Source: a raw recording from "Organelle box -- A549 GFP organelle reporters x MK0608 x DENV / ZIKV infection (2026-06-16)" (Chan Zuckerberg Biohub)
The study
Live A549 human lung adenocarcinoma cells carrying one GFP organelle marker and one mCherry virus reporter are filmed with or without dengue or Zika virus, and with MK-0608 (an inhibitor of viral genome replication) or its solvent DMSO.

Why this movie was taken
It is one of 9 fields of the uninfected, DMSO-treated control for the Zika set; fields of one well may overlap. Top left: GFP-SEC61B, marking endoplasmic reticulum (maximum projection, perhaps not the whole cell depth). Top right: label-free phase, one plane. Bottom left: mCherry pAL17, a ZIKV translocation sensor; from general knowledge, such sensors are ER-anchored and enter the nucleus once cut by the viral protease. Bottom right: merge, GFP green, mCherry magenta. Spinning-disk confocal, 0.353 µm per pixel, gamma 0.7, fixed contrast; the brightest parts can saturate. Only 4 frames, at 0, 6, 12 and 18 h after the first; cells can move, divide or detach unseen between them. No correction for bleaching, drift or focus was added.

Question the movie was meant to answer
Without virus or drug, how do the cells, the ER marker and the sensor look, and does any of them change over 18 h?

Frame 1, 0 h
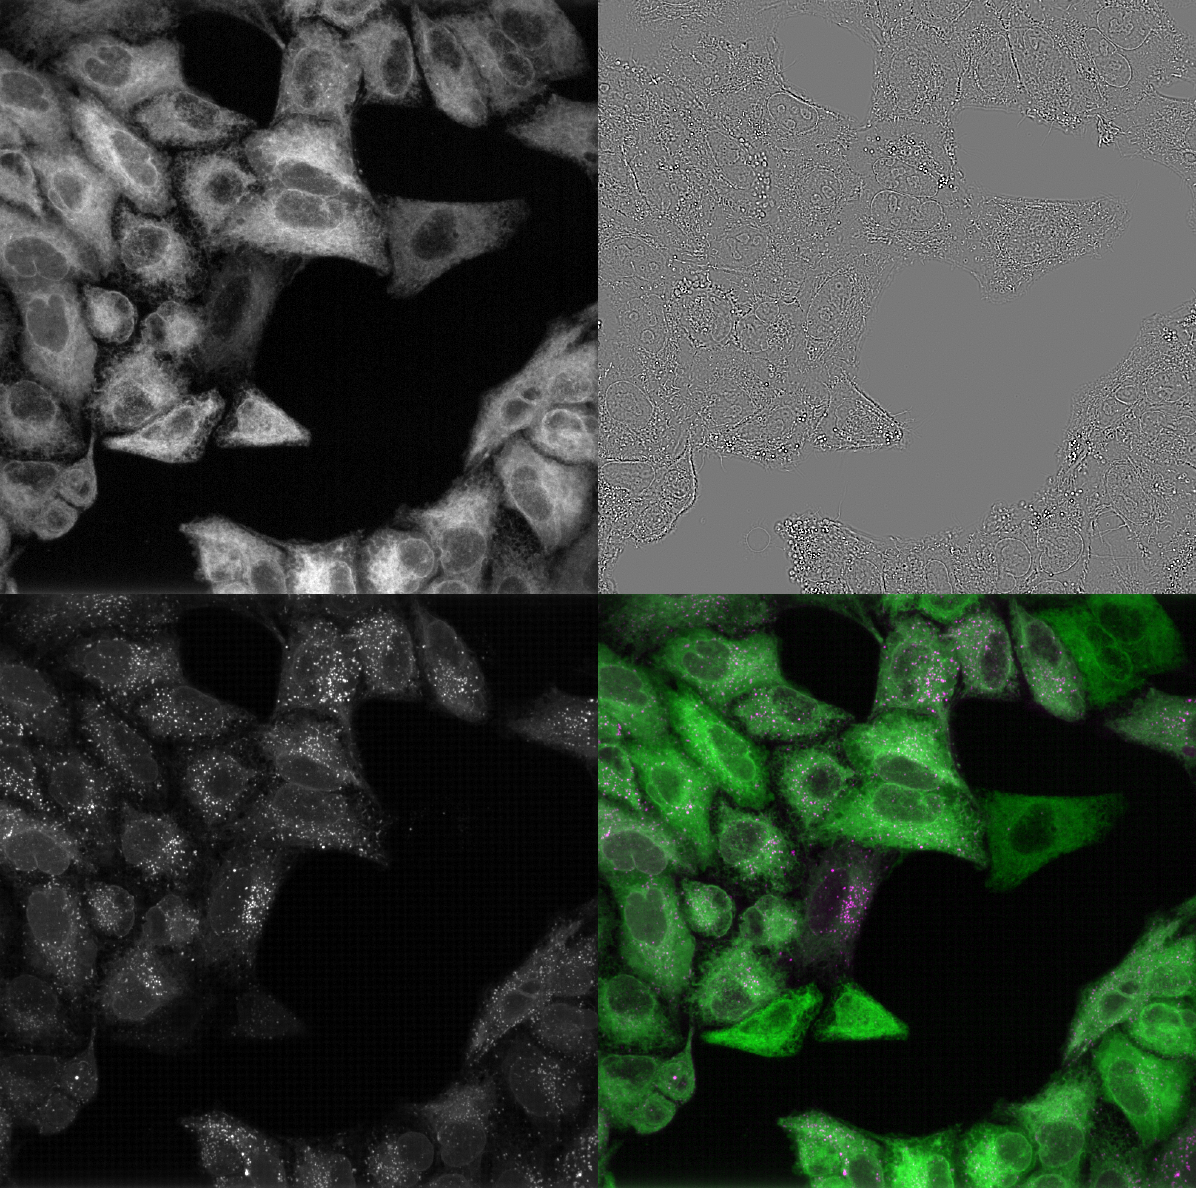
These A549 cells form an epithelial sheet around cell-free gaps, which take up about a third of the field. Their ER carries GFP-SEC61B, a subunit of the Sec61 translocon through which new secretory and membrane proteins enter the ER. Zika virus makes its polyprotein and replicates on this membrane, so the sensor is probably anchored there until NS2B-NS3 protease frees its mCherry part to enter the nucleus, as in a published ER-anchored flavivirus reporter (PMC9640912). With no virus and only DMSO, this well tests how stable the ER and the uncut sensor are over 18 h.

The ER looks intact: SEC61B outlines nuclear envelopes, is dense around nuclei and thins to a lacy network at cell margins. Signal over nuclei may partly be ER above or below them, since this is a projection.

The sensor shows a faint cytoplasmic haze and many bright puncta, often clustered beside the nucleus. These are probably lysosomes or autophagic bodies, because mCherry resists acid and lysosomal proteases (PMC3931630, PMC10085801); aggregates are an alternative. Most nuclei of sensor-expressing cells also carry diffuse signal, typically about 0.8 of the level in the ER-rich cytoplasm beside them. With no protease present, that ratio is the baseline that infected cells must exceed.

Expression varies: one cell has little SEC61B but many sensor puncta, while several gap-edge cells have SEC61B and almost no sensor. Spread, tapering cells border the gaps, leaving room to migrate or divide.

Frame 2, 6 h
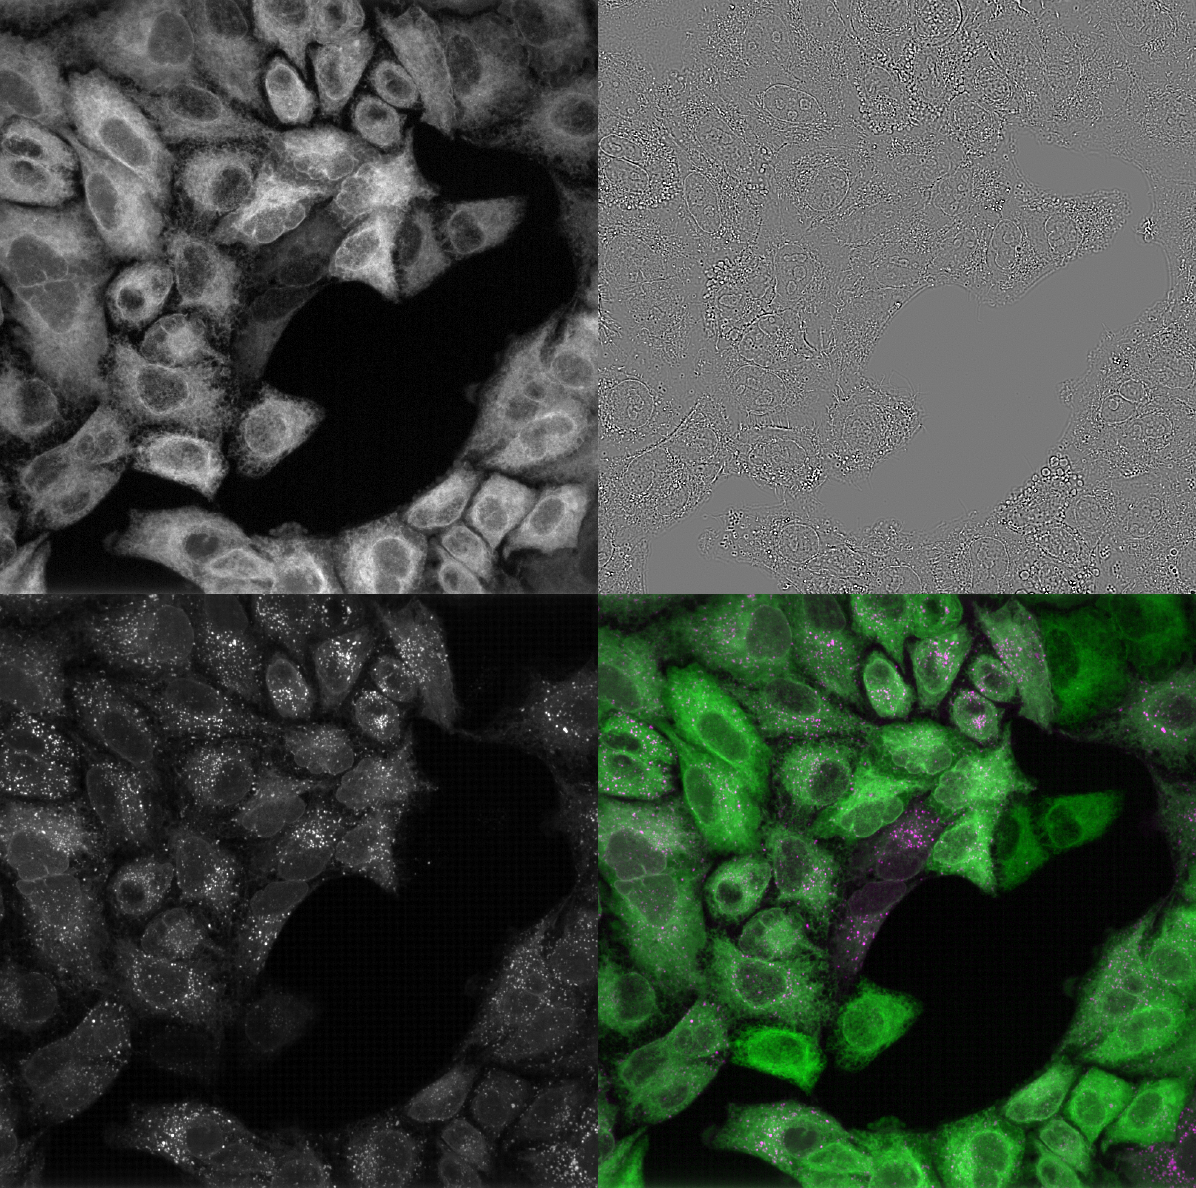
The sheet is growing and closing its gaps: cells now fill the upper-left gap, spread cells have joined the upper-right and lower-right margins, and the cell-free share has dropped from about 36% to 24%. Division probably contributes. Where one SEC61B-poor, sensor-rich cell stood, two neighbours now share that unusual signature, and the single sensor-poor cell projecting into the gap has likewise become a pair. Mitosis itself fell between frames, but matched expression suggests daughters inheriting the parent's ER and stable transgenes. Both SEC61B-poor cells hold sensor puncta, as expected if lysosome-like bodies are shared out at division.

The two large central cells also seem to have become four, several with lobed nuclei; this may reflect recent nuclear reassembly, though some nuclei were already indented at 0 h and lobing also occurs in interphase cancer cells. Just above them, where two broad, puncta-rich cells bridged the gaps, about four small, compact, puncta-rich cells now stand, probably their daughters not yet respread.

SEC61B still marks a continuous ER and nuclear envelope. The sensor faintly outlines some nuclei, supporting ER anchoring. Its puncta persist and nuclear signal stays near 0.8 of the neighbouring cytoplasm, so growth and probable division have not mimicked protease-driven translocation.

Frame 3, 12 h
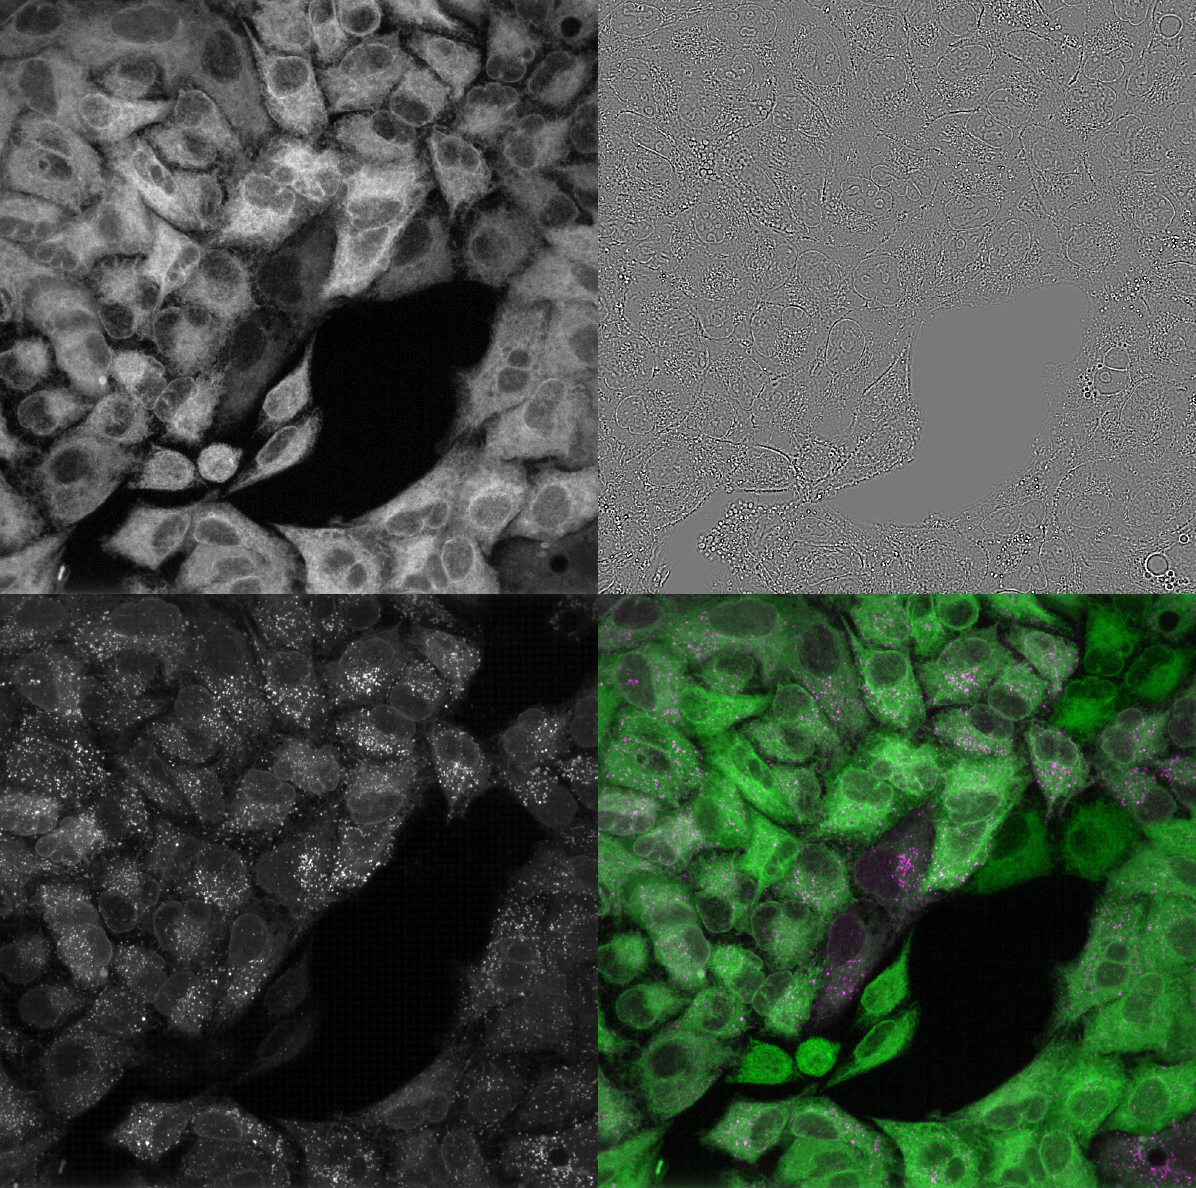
The sheet keeps growing and closing its gap, to about 14% of the field: the narrow upper arm has filled as the sensor-poor pair meets cells from the opposite side, probably through spreading and migration as well as division. At the left margin, two bright-SEC61B, sensor-poor cells are now four, one rounded and two tapered. Their shared signature suggests both divided unseen, and the two tapered cells tend to keep the slightly stronger sensor haze of the founder nearest the gap. The rounded cell could be near mitosis or loosely attached. The SEC61B-poor pair remains two, broader than before, so this lineage has kept its low expression while growing.

Some central nuclei are still lobed while others look smoother, so recent reassembly cannot explain all the lobing; stable nuclear irregularity is likely too. Near the right border, two cells each hold a round body about 6 to 7 µm across with a sharp phase rim that excludes SEC61B, probably a vacuole.

Elsewhere SEC61B still forms continuous ER and nuclear rims. Diffuse sensor signal across the sheet is about a quarter higher than at 0 h and puncta are slightly denser, perhaps because packed cells are thicker or the sensor is accumulating. Nuclei stay at roughly 0.8 to 0.9 of the cytoplasm beside them, so crowding and probable division still do not mimic protease cleavage.

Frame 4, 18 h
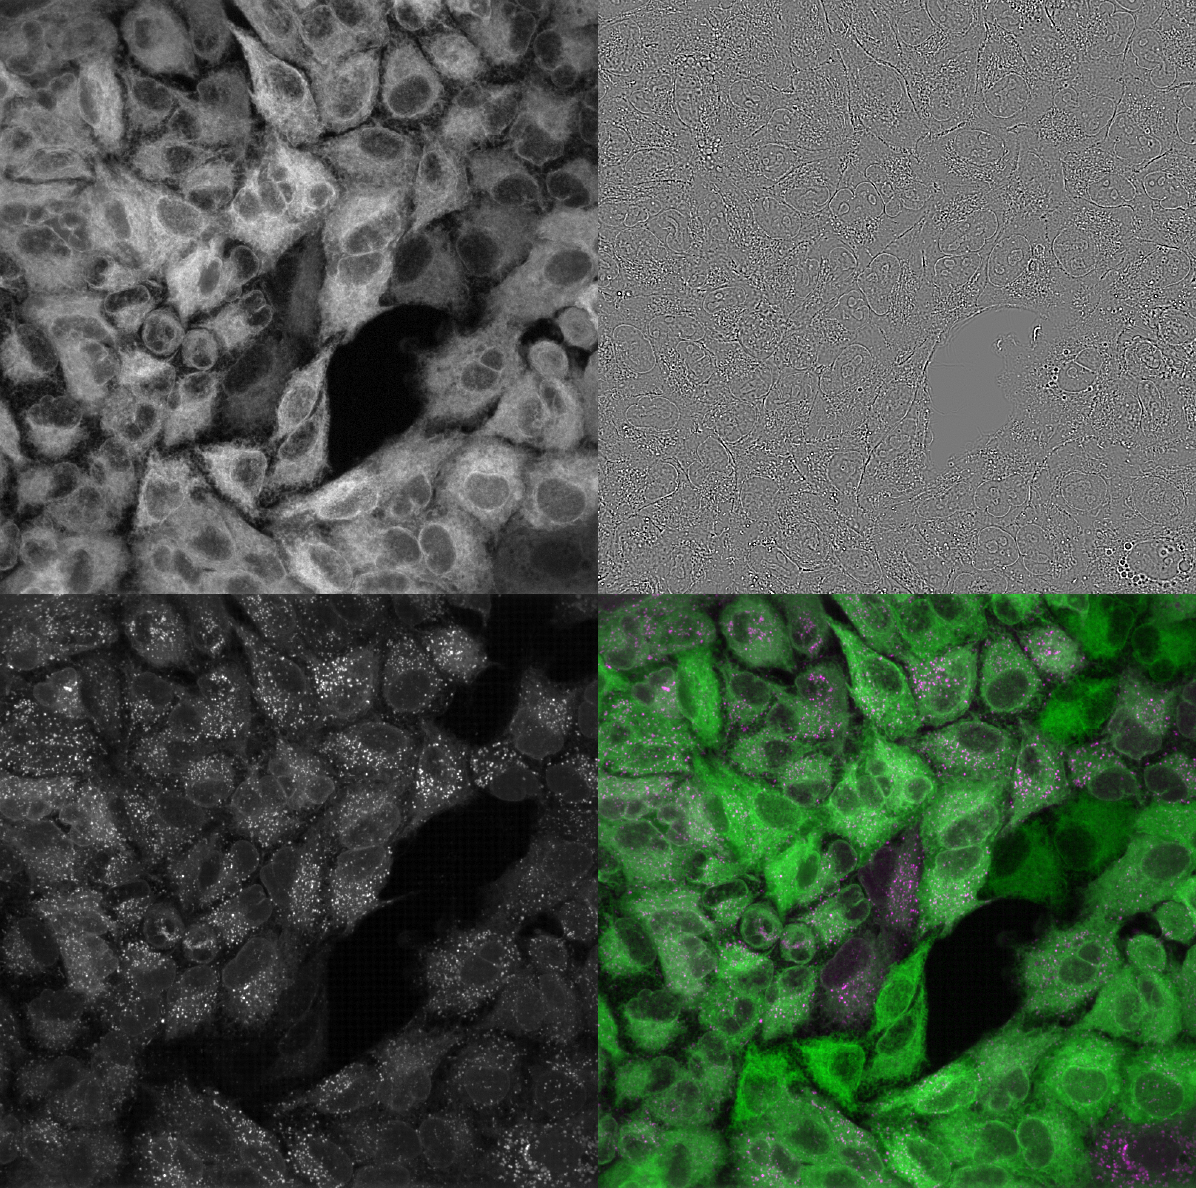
The sheet has nearly sealed itself: cells along the right and lower margins spread inward, leaving about 30% of the main gap's area at 12 h, and the four bright-SEC61B, sensor-poor cells have flattened across the lower-left channel. The group is still four and its rounded member has respread, so at 12 h it was probably a daughter finishing division rather than a cell entering mitosis. The SEC61B-poor pair keeps its signature, and the upper cell is narrower than before, probably squeezed by its neighbours.

Beside that pair, two similar rounded cells now sit side by side with ring-like SEC61B and central sensor signal. Two more rounded cells flank a small new cell-free space at the right border. Both couples are probably new daughters, though loosening or dying cells could look alike.

Elsewhere the ER and nuclear rims remain continuous. Sensor puncta persist, and nuclei still carry about 0.8 of the signal in the cytoplasm beside them. Over 18 h, then, this control grows and packs together while both proteins keep their distribution; signal over cells has risen since 0 h, by about 13% for SEC61B and a quarter for diffuse sensor, as crowding or continued expression could produce. Scattered rounding, vacuoles and lobed nuclei belong to its baseline and should not by themselves be credited to virus.

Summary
These A549 cells form a growing epithelial sheet. Their ER carries GFP-SEC61B in the translocon, and the viral sensor, with no protease to cut it, is probably anchored in the same membrane. At 0 h the cells surround wide gaps, about a third of the field. SEC61B marks nuclear rims and a lacy peripheral ER, while the sensor shows a weak haze, diffuse nuclear signal slightly below that of the cytoplasm, and many puncta, which are probably lysosome-like. By 6 h the upper-left gap has filled. One SEC61B-poor cell and one sensor-poor cell have each apparently become a pair, suggesting unseen divisions that passed on their expression levels, and a cluster of small, puncta-rich cells has appeared above the central cells. By 12 h the gap's upper arm has closed, and two bright-SEC61B, sensor-poor cells have apparently become four, one of them rounded. By 18 h that cell has respread, cells have closed the lower-left channel, and only about 5% of the field is cell-free. Spreading and migration probably helped division close the sheet. The ER stayed continuous and the sensor showed no general shift into nuclei.

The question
Largely answered for pattern, less so for amount. Without virus or drug, all four frames show a continuous ER with clear nuclear rims, and a sensor that is faint and punctate. In about a dozen sampled nuclei per frame, diffuse nuclear sensor stays near 0.8 of the adjacent cytoplasm from 0 to 18 h. In a Zika-infected, DMSO-treated field of the same experiment the same ratio reaches about 3 at 12 h and 5 at 18 h in sampled responding cells, and SEC61B there gathers into bright masses beside many nuclei. The control therefore stays clearly apart from a real response.
Amounts do drift: over cells, diffuse sensor rises by about a quarter and SEC61B by about 13%. The sensor also rises in the other uninfected fields examined, two from this well and one from an MK-0608 well. Thicker, more crowded cells or accumulating protein could cause this, and bleaching was uncorrected. The baseline is uneven: expression differs between cells, and rounded cells, lobed nuclei and vacuoles occur. Six-hour gaps hide brief events such as mitosis. Fields of one well are not independent replicates.

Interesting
1. Sensor puncta persist from 0 to 18 h, often beside nuclei, and become slightly denser. They could be lysosomes or autophagic bodies holding undegraded mCherry, which survives in lysosomes in other work (PMC3931630), or they could be aggregates. Persistence is certain, identity is not. LysoTracker or LAMP1 labelling and blocking autophagy would test it.

2. Expression appears heritable and the two transgenes vary separately: SEC61B-poor and sensor-poor cells each seem to produce matching daughters. Silencing or different integration sites could explain this. Because some cells make almost no sensor, the sensor could fail to report infection in them. Inheritance is likely, but incoming neighbours are not excluded. Imaging every 10 minutes with lineage tracking, plus sorting and regrowing each class, would test it.

3. Vacuoles appear in a few cells. The SEC61B-poor, sensor-rich cell in the lower-right corner has one body about 6 µm across at 12 h, and at 18 h many smaller phase-rimmed bodies around its nucleus, in the zone where its sensor puncta gather. Swollen endosomes, lysosomes or macropinosomes, lipid droplets, or stress could cause this; Zika is known to induce ER-derived vacuoles in other work (PMC6971992). Their presence is fairly certain, their origin is not. Fluorescent dextran uptake, a lipid-droplet dye, Rab7 or LAMP1 labelling, and counts across control wells would test it.

